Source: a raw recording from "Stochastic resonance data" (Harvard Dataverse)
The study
The authors patch-clamp isolated rabbit sinoatrial node (heart pacemaker) cells in current clamp (perforated patch), inject sine-wave or noise currents of different amplitudes, and image calcium, to examine the role of stochastic resonance in these cells.

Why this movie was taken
It is one of forty recordings made with different stimuli, not selected for what it shows; some may be repeat trials on one cell. Left: calcium indicator fluorescence (dye not recorded), grey, fixed contrast. Right: the same field as smoothed dF/F, black 0 to white 0.46, relative to each pixel's slowly varying 25th percentile; movement or focus shifts also show here. No stimulus 0-10 s (frames 1-250, the movie's own baseline); 50 pA white-noise current through the pipette 10-20 s (frames 251-500). No drug is listed. 500 frames, 40 ms each, the whole recording; each averages 4 camera frames (100 per second, inferred from the voltage trace), binned 2x2. Voltage is not shown and pixel size is unknown. No label identifies the patched cell; other cells or debris may be in view. Straight horizontal steps or a fine grid are probably camera artefacts.

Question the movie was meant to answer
Does the cell's calcium signal differ between the baseline and the noise-current period, and if so, where and how?

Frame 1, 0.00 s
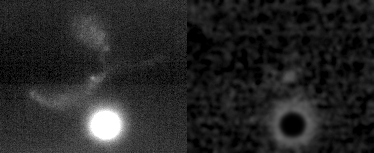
Sinoatrial node cells fire without any outside trigger. During diastole, ryanodine receptors on the sarcoplasmic reticulum release small local puffs of calcium. The sodium-calcium exchanger extrudes that calcium and carries inward current, which joins the funny current and calcium-channel currents to bring the membrane to threshold. L-type channels then open and trigger release throughout the cell, and SERCA refills the store. In weakly firing or dormant cells, local releases may persist without reaching threshold. The experiment asks whether injected noise can carry such a cell across it, as stochastic resonance would predict.

The likely pacemaker cell is the dim, slender, bent one, with a narrow middle, a tapering lower arm and a faint process extending from its bend. A thin neck joins it to a broader, brighter, mottled upper end, which may be part of the same cell or a second one. The very bright round body beside it is probably a rounded, calcium-overloaded or damaged cell. Its core saturates the camera, so the blank dF/F there says nothing about calcium.

No current is being injected yet, and the slender cell shows no cell-wide transient. One small, weak dF/F rise sits near its narrow middle, possibly a local release. The ring around the round body is also modestly raised, which could be real calcium, scattered light or a shift in focus. One frame cannot establish rhythm or dormancy.

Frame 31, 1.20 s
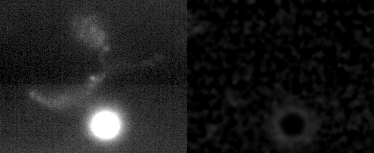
The slender cell is quiet for most of this unstimulated interval but not silent: at 0.88 s it makes a small, brief calcium rise along most of its length. The lower arm begins to brighten from about 0.76 s, the narrow middle joins at 0.84 s, and the base of the process follows by 0.88 to 0.92 s; all are near rest again by about 1.05 s. Such a broad rise, without visible shortening, could be a small subthreshold depolarisation opening a few L-type channels, or local releases recruiting one another. The upper end does not take part.

Isolated rabbit sinoatrial cells that beat spontaneously fire about three times a second (3.4 per second in PMC4313601), so regular firing should have shown here. One weak event in over a second suggests a dormant or near-dormant cell, though voltage is not shown.

The small rise at the narrow middle fades by 0.20 s and flares again as a compact spot at 0.28 to 0.32 s. That repeat suits local ryanodine-receptor release ended by diffusion, SERCA and sodium-calcium exchange.

The ring around the round body fades smoothly over the second, while the upper end dims far less. The body itself is therefore probably dimming, through slowly falling calcium or bleaching, rather than the illumination settling.

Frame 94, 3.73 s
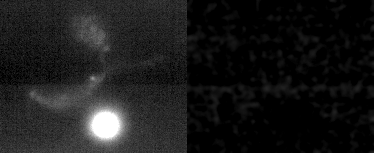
The slender cell makes its clearest local calcium release so far, a compact bright spot where the lower arm meets the narrow middle at 3.49 to 3.53 s. The spot is absent at 3.45 s, has no horizontal band with it, and is gone by 3.73 s. It stays confined, as expected if a cluster of ryanodine receptors opens and SERCA, diffusion and sodium-calcium exchange clear the calcium before neighbours are recruited. In beating rabbit sinoatrial cells such local releases are typically about 7 µm across and last some 40 ms (PMC3695077), so the short life fits; pixel size is unknown, so its width cannot be compared.

A fainter rise lies at nearly the same place at 3.29 s, but it is close to the flicker and to the camera's horizontal step, so it remains only a candidate.

No rise spreads along the arm, middle and process together between 1.20 and 3.73 s. That makes regular beating very unlikely and favours dormancy, with subthreshold voltage unseen.

The round body goes on dimming until about 3 s and then stops. Its glare falls by the same proportion at every distance and its edge stays equally sharp, which favours a real change in that body's fluorescence over movement or a focus shift.

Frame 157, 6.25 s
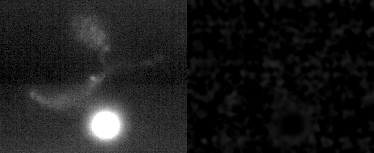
The slender cell still does not fire, but it produces several weak calcium rises, some local and some spread along the cell. At 4.69 s a dim rise lies along the lower arm and runs thinly through the narrow middle. By 4.97 s there is instead a compact spot at the middle, with no horizontal band to explain it. At 5.41 s a weak rise reappears along the arm, at the middle and near the base of the process, and has largely faded by 5.85 s. The background lifts too at 5.41 s, but the cell rises more than its surroundings, so part of this is probably real.

Ryanodine-receptor clusters may be releasing calcium at separate sites, or the membrane may be making small fluctuations that let in a little calcium along the cell, without either reaching threshold. The broad rises are much weaker than the one at 0.88 s, so the two explanations cannot be separated. The upper end never joins in.

The round body is brightening again, its ring faintly visible from about 5.1 to 5.4 s. Bleaching alone cannot explain a return; a slow rise in its calcium is the simplest reading.

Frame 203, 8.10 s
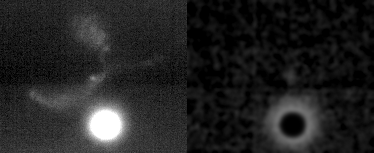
The round body is slowly brightening, more than 1.5 s before any current is due, so the injected noise cannot be the cause. Its ring strengthens from 6.57 to 8.10 s, and the saturated disc in the raw image widens. This climb, still unfinished after over a second, is far slower than an action-potential transient. The glare grows by the same factor at every distance from the body, its edge stays equally sharp and its centre does not shift, so movement or defocus is a poor explanation. The body is probably gaining calcium, through store leak or influx outpacing SERCA and sodium-calcium exchange, with the ring mostly glare from its core.

The slender cell still does not fire. At 6.57 s a diffuse rise appears on its lower arm; at 6.61 s the narrow middle joins, and by 6.69 s only a compact spot at the middle stands out. A weak patch between the two sites remains at 6.85 s and is gone by 7.17 s. Calcium from the arm may have recruited ryanodine receptors at the middle, or two sites released one after the other; no front is seen crossing between them. A weaker rise follows on the arm at 7.54 s, and at 8.10 s a faint spot reappears at the middle, consistent with repeated local release there.

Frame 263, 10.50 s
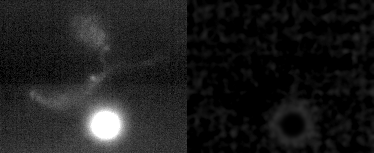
The slender cell has not answered the first half-second of noise current with a cell-wide transient. At 10.10 to 10.18 s, about 0.1 s after onset, a compact dF/F spot appears at its narrow middle and is gone by 10.38 s, while the upper end and far arm stay quiet. This looks like another brief ryanodine-receptor release. Noise could promote such release by briefly opening L-type channels, but an equally strong spot appeared at the same site at 8.66 s, before any current, so the timing may be chance.

The last two unstimulated seconds were also the busier part of the baseline. At 8.26 s a diffuse rise covered the broad lower arm and reached the middle, but hardly the far tip or process, and the 8.66 s spot followed. Calcium release was therefore active in this cell, but stayed partial.

The round body's rise peaks near 8.5 s and reverses before the current starts, continuing smoothly down to 10.50 s. A slow calcium oscillation, with SERCA and extrusion overtaking leak or influx, would do this. Its edge keeps the same sharpness and its centre does not move through the rise and fall, which makes a reversible movement or focus shift unlikely.

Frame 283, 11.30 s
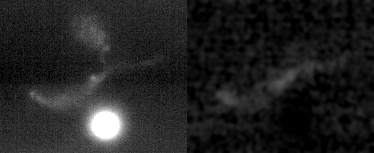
The slender cell now gives repeated broad calcium responses, beginning about 0.6 s into the noise current. At 10.58 s dF/F rises in the narrow middle; one frame later it has also risen in the process and, more weakly, the far lower arm. It dips slightly, then rises a second time at 10.74 to 10.82 s, now strongest in the arm and neck, and has faded by 10.98 s. The next starts abruptly at the middle at 11.14 s and builds along the arm and process to 11.30 s. The nearest earlier match is the single broad rise at 0.88 s, before any current.

Appearance at distant sites within a frame or two suggests depolarisation opening L-type channels and triggering release along the cell, rather than one slow wave. The double and prolonged shapes suggest the membrane being pushed up more than once. These may be action potentials or large subthreshold responses; voltage would decide.

The middle leads and the arm strengthens later, perhaps because thin regions have more membrane per volume, or because a local release starts there. The outline barely shifts, so contraction is not needed to explain the rise.

The upper end stays near background, so it may be another cell, or respond too weakly. The round body's ring keeps fading independently.

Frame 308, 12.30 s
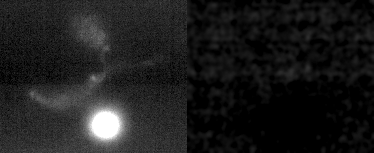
The slender cell keeps responding to the noise current, but its responses are brief, uneven and separated by quiet. The rise at 11.30 s is gone by 11.46 s, having halved in about 0.07 s. That is not unusually fast: transients in beating rabbit sinoatrial cells decay with a time constant near 60 ms (PMC4313601), so SERCA and sodium-calcium exchange acting on a small load are enough to explain it.

At 11.78 to 11.82 s calcium rises at the narrow middle and in the lower arm, with little in the process, and has faded by 11.98 s. At 12.06 s the arm, middle and process all rise together within about one frame, as strongly overall as at 11.30 s, and this response fades through 12.14 s to background by 12.18 s. At 12.30 s there is only a trace at the middle.

Noise is probably depolarising the membrane by varying amounts, recruiting L-type channels and store release unevenly; incomplete store refilling could add to this. The shared onset at 12.06 s again favours an electrical trigger over a wave. Broad responses now recur within a second, unlike in baseline, but action potentials remain unproven. The upper end still does not join in.

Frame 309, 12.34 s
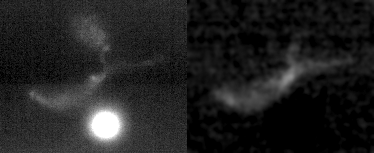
The slender cell has just switched on along almost its whole length, in the clearest sign yet of electrically synchronised calcium entry and release. Only a trace remained at its narrow middle at 12.30 s. One 40 ms frame later, dF/F is raised along the lower arm to its far tip, through the middle and out along the process, with a faint extension up the neck.

Calcium waves in heart cells typically travel about 0.1 mm/s, or only a few micrometres per frame, so a single wave from the middle is unlikely. Depolarisation probably opened L-type channels throughout, with ryanodine receptors amplifying the influx. The signal follows the cell rather than a camera band, and the outline barely shifts, so movement alone is a poor explanation.

The middle is strongest, but the far tip rises in the same frame, which weakens my idea that the lower arm always lags. The upper end stays near background, so it may be a separate cell. An action potential is plausible, but unproven without voltage.

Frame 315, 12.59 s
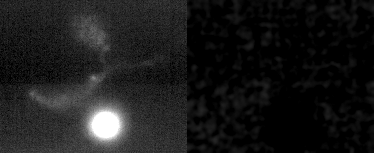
The slender cell completes a whole, brief calcium transient, with clearance overtaking entry and release within two frames of the upstroke. dF/F peaks at 12.38 s along the lower arm, middle, process and neck, then falls stepwise to background by 12.59 s, about a quarter of a second after it appeared. This graded fall along a nearly still outline supports SERCA uptake and sodium-calcium exchange more than a twitch, although a slightly darkening background may hide the last traces.

The brightest part, the narrow middle, drops to the lower arm's level by about 12.46 s. The neck and process are almost gone at 12.51 s, while the wider arm keeps a weak signal until 12.55 s. Thin regions probably both load and clear faster because they have more membrane per volume; diffusion into the arm could add to this.

The neck rises clearly but the upper end does not, so a cell boundary or poor signal there remains possible. An action potential is still unproven.

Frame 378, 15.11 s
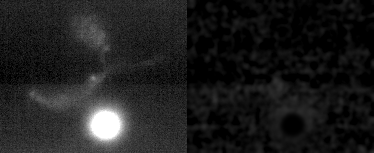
The slender cell keeps answering the noise with small, brief calcium transients, none as large as the one at 12.34 s. At 13.35 s dF/F peaks along the lower arm, middle, process and neck, and the diffuse patch left at 13.43 s is its tail. At 13.71 to 13.83 s mainly the narrow middle rises. At 14.07 s the whole length lights again, brightest at the far arm and the middle and out along the process, and at 14.75 s a further transient fills arm, middle, process and neck. Each broad rise takes only a frame or two and clears within about 0.2 s, with the cell quiet at 14.27 to 14.67 s and again from about 14.9 s. A faint spot at the middle at 15.11 s lies in a raised camera band and is doubtful.

The regions rise together, within the 40 ms resolution, which favours depolarisation opening L-type channels with modest store release over a travelling wave. The three broad rises are about half the height of the 12.38 s peak and about 0.7 s apart, so the cell may be making subthreshold or partial responses when the noise pushes it far enough, perhaps paced by recovery of its channels and store.

The round body's ring returns from 14.27 s and strengthens to 15.11 s. This second slow rise makes a recurrent process, probably calcium cycling, more likely.

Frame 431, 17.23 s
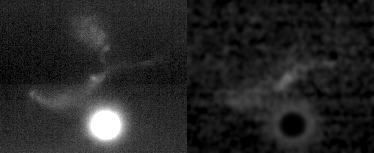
The slender cell continues its run of small transients, at uneven intervals but without a long lull. At 15.63 s calcium rises along the lower arm and middle, with weaker signal in the neck and far process, having climbed from rest in about two frames; it is gone by 15.83 s. A faint rise follows at 15.99 s. At 16.51 s the narrow middle, lower arm, process and neck are raised again, and the middle stays up longest, to about 16.65 s. A weaker rise centred on the middle comes at 16.87 to 16.91 s, and from 17.19 s a stronger one fills the middle, then much of the arm, process and neck by 17.23 s.

The shared pattern again suggests depolarisation opening L-type channels with ryanodine-receptor amplification. The larger rises are roughly 0.7 to 0.9 s apart while the strength varies, so the noise probably sets how far each depolarisation goes, and recovery of calcium channels or store refilling may set how soon another can follow. Spiking remains unproven. The upper end still does not join in.

The round body's ring climbs to about 16.2 s and levels off, dimming slightly by 17.23 s, while the slender cell switches on and off several times. Its slow cycle is therefore separate.

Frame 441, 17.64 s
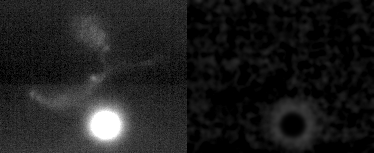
The slender cell completes another transient along most of its length, then clears it over about 0.3 s. The narrow middle is already near its maximum at 17.23 s. The lower arm, far tip, process and neck reach theirs at 17.27 to 17.31 s, when the middle is beginning to fall. This broad, fast recruitment again favours depolarisation opening L-type channels, with ryanodine receptors amplifying the entry. The middle's lead of about 40 ms could reflect its thinness or a local release there; either could give this order.

The signal then falls in two steps. It drops by 17.35 to 17.39 s, pauses or rises slightly at the middle and neck until about 17.45 s, and reaches background by 17.56 to 17.60 s. The pause makes this decay slower than those before it, and suggests a second small push from the noise, or a little further release, while SERCA and sodium-calcium exchange were already removing calcium. All parts clear over the same interval, so no region can be said to hold its calcium longest.

The upper end still shows no clear rise, and the round body's ring dims only slightly.

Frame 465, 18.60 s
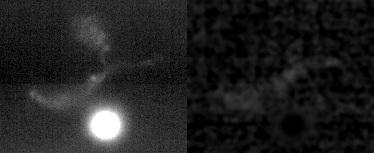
The slender cell rests for most of this interval despite continuing noise, then its narrow middle begins a slow calcium rise that spreads into a dim rise of the whole cell. From 17.64 to 18.28 s nothing stands out. The middle starts to brighten at about 18.32 s, reaches a plateau by 18.36 to 18.44 s and holds it, while the lower arm, process and neck lag and catch up at 18.56 to 18.60 s.

This order separates two explanations: calcium was raised at the middle for about a quarter of a second before the rest of the cell joined. Sustained or repeated ryanodine-receptor release there could feed the sodium-calcium exchanger, whose inward current would help the noise depolarise the cell. In beating rabbit sinoatrial cells, local releases likewise build up before an action potential and accelerate the approach to threshold (PMC3695077). A small, lasting depolarisation acting first at a sensitive site would look similar, and voltage would be needed to tell. The rise was still small at 18.60 s and may still be growing.

The round body keeps dimming as the slender cell activates. Its two peaks, about 8 s apart, span baseline and noise, so the current need not drive them; a slow calcium oscillation is the likeliest cause.

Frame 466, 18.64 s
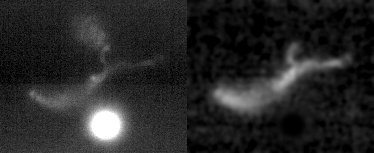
The slender cell now fires a synchronised calcium transient, so the dim rise at 18.60 s was the foot of a large response. Within one 40 ms frame, dF/F jumps severalfold along the lower arm to its far tip, through the narrow middle, out along the process and up the neck.

The far arm brightens in the same frame as the middle. A wave spreading from the middle would not reach it so quickly, so depolarisation opening L-type channels, amplified by ryanodine receptors, is the better explanation. The foot had lasted nearly 0.3 s at the middle, too long to be an upstroke caught within one averaged frame, so local release there may have helped the noise reach threshold. An action potential is likely, but voltage would decide.

The signal stops where the neck meets the upper end. That end's resting fluorescence is at least as bright as the arm's, so weak dye is a poorer explanation and a separate or uncoupled cell is more likely. The round body does not respond.

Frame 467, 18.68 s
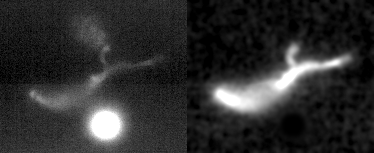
The slender cell is still loading calcium: entry and release outpace clearance for at least another 40 ms, and the rise at 18.64 s was mid-upstroke, not peak. dF/F roughly doubles in place along the far arm, narrow middle, process and neck, with no front moving between them. The raw fluorescence brightens too while the outline holds still, so contraction is a poor explanation. This fits sustained depolarisation, with L-type entry and ryanodine-receptor release adding up along the cell. An action potential is the likeliest cause, still unproven without voltage.

The far arm, middle and much of the process now reach the top of the display scale, so their true peaks cannot be compared there. The stretch between arm and middle rises less, perhaps because it is thicker or has fewer release sites, though glare from the nearby round body could also dilute dF/F there.

The upper end still stays dark beyond the neck, supporting a separate or uncoupled cell.

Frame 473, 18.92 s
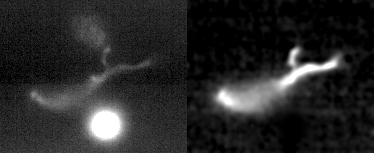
The slender cell passes its calcium peak and begins to contract, the first clear twitch in these views. dF/F climbs in place until about 18.72 to 18.76 s. Meanwhile the process shortens, its tip pulling back toward the bend from 18.72 s and farthest, by roughly a fifth of the process's length, at 18.84 to 18.88 s; the neck bends with it. Calcium rises first and shortening follows within roughly 0.1 s, as expected if calcium binds troponin and activates the cell's sparse myofilaments.

From 18.80 s the lower arm dims steadily and the narrow middle's signal narrows, so SERCA and sodium-calcium exchange are now outpacing entry and release. The cell is still well above baseline at 18.92 s, so this transient outlasts the one at 12.34 s. It is also about four times as high, in the raw fluorescence as well. A fuller action potential with greater store release could explain that, though voltage is unseen.

The process and neck stay brightest, but they have moved onto previously darker pixels, inflating dF/F. The upper end still shows no transient.

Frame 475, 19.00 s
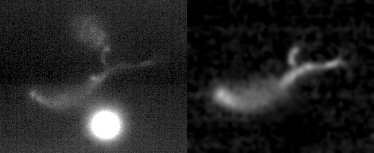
The slender cell is now clearing calcium everywhere at once and starting to relax. In 80 ms, dF/F falls in place by roughly 40% along the broad lower arm. The far tip, narrow middle and process drop from the top of the display scale to mid-range, with no front retreating along the cell. Such a shared decline fits repolarisation closing L-type channels and ryanodine-receptor release ending, while SERCA and sodium-calcium exchange work along the whole length.

The process appears to straighten and reach slightly outward again by 19.00 s, probably as calcium leaves troponin and the elastic cell recoils. As it slides back, part of its fading dF/F may be motion, so the lower arm, which barely shifts, is the better guide to clearance.

Some 0.4 s after the upstroke, the cell remains above baseline, compared with about a quarter of a second for the whole 12.34 s transient. This supports a larger calcium load here, perhaps from a fuller action potential. The upper end and round body take no part.

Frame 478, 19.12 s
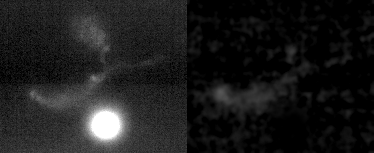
The slender cell has almost finished its large calcium transient: release has ended, and SERCA and sodium-calcium exchange have brought most of the cell close to baseline by 19.12 s, about half a second after the upstroke began. dF/F falls frame by frame along the whole cell, with no front retreating and no new release interrupting the decline.

The narrow middle, process and neck start brighter than the broad arm, yet drop below it and nearly vanish, while the arm and its far tip keep a weak signal. Faster clearance through a larger surface-to-volume ratio could contribute, but the narrow far tip stays brightest, so thinness alone does not explain the order. Relaxation probably exaggerates it: the process extends outward again, leaving the pixels it had brightened while shortened. The nearly still arm remains the safer measure of calcium removal.

The upper end and round body still show no matching transient, and an action potential remains likely but unproven.

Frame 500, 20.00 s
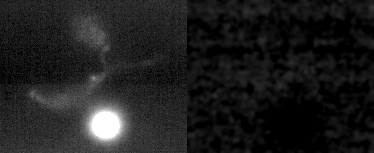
The slender cell clears its large transient by about 19.28 s and then responds to the noise twice more before the recording ends. At 19.32 to 19.36 s a small rise runs along the lower arm, middle and neck and fades by about 19.5 s. The cell is quiet from then to 19.80 s. At 19.88 s the narrow middle rises as strongly as in most earlier small transients, with weaker signal in the process, neck and arm, and this is nearly cleared at 20.00 s. There is no second twitch. The noise was therefore still reaching an excitable cell, but it did not evoke another large transient; calcium-channel recovery or store refilling may have limited it.

Overall, its calcium does differ between periods. Baseline shows local releases, mainly at the middle and adjoining arm, and one clear broad rise, at 0.88 s. The current brings frequent broad, nearly synchronous rises along the arm, middle, process and neck, most of them small and one large with a twitch. This suggests noise carried a quiet but excitable cell towards, and probably once across, threshold, and that it is the patched cell. The upper end and round body show no matching response. One noise amplitude, without voltage or a recovery period, cannot establish stochastic resonance.

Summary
A sinoatrial cell fires when ryanodine-receptor releases, through sodium-calcium exchange, join membrane currents to reach threshold; L-type channels then trigger release throughout the cell, and SERCA and exchange clear it. During the unstimulated 0-10 s the slender cell was quiet but not silent: it made local releases, mainly at its narrow middle (0.28, 3.53, 6.69 and 8.66 s), partial rises of the arm (as at 8.26 s), and one small broad rise at 0.88 s. Noise current brought broad rises from 10.58 s on, peaking at 10.62-10.78, 11.30, 12.06, 12.38, 13.35, 14.07, 14.75, 15.63, 16.51 and 17.27 s. Each was brief and regions rose nearly together. The largest, about four times higher than any other, followed a slow rise at the middle from 18.32 s, jumped along arm, middle, process and neck by 18.64 s, peaked near 18.72-18.76 s with a twitch, and cleared by about 19.28 s. Weaker responses followed at 19.36 and 19.88 s. Such rapid recruitment favours depolarisation over a calcium wave, but voltage was unseen. The round body's slow cycle, about 8 s from peak to peak, was independent.

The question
Yes, the slender cell's calcium differs between periods, mainly in how often the whole cell takes part. Counting rises of the cell's mean signal of at least about 13 times the frame noise, there was one in 10 s of baseline and ten in 10 s of noise. Baseline rises are mostly at the middle and adjoining arm; noise-period rises extend along the arm, middle, process and neck, but not the upper end. The clearest are 12.34-12.59, 14.07, 14.75, 17.19-17.56 and 18.60-19.12 s. The response was not immediate and its size was uneven. The movie answers where and how clearly, but why only partly. It has one trial, one amplitude, no recovery period and no voltage, and baseline activity was already rising near 8 s, so chance resumption, action potentials and stochastic resonance cannot be settled. In another recording from this dataset with the same listed amplitude (577), a cell quiet at baseline gave 17 large, nearly equal transients during noise and fell quiet again afterwards, which makes a causal effect more plausible here.

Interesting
1. Calcium stops where the neck meets the upper end, even at 18.64-18.76 s, when that end changes by only about 2%. It may be a separate or uncoupled cell, or a damaged part. The stop is fairly certain, its cause is not. A membrane stain, dye transfer or photobleaching recovery across the neck would test this.

2. Responses vary in size: most are small, brief and barely move the outline, whereas that at 18.64 s is far larger, lasts longer and shortens the process. The small ones may be subthreshold or partial responses and the large one a full action potential, or all may be action potentials with different store loads. I am confident of the difference, unsure of the cause. Aligned voltage, repeats of the same noise trace and caffeine-tested store content would separate these.

3. The narrow middle is the recurrent site of local releases, and it was raised for about a quarter of a second before the rest of the cell joined the largest transient. It may hold excitable ryanodine-receptor clusters that help noise reach threshold. Confidence in the site is moderate, in its causal role low: the slow lead was clear only once, and in most small transients no region clearly led. Faster confocal imaging, ryanodine and receptor staining would test it.

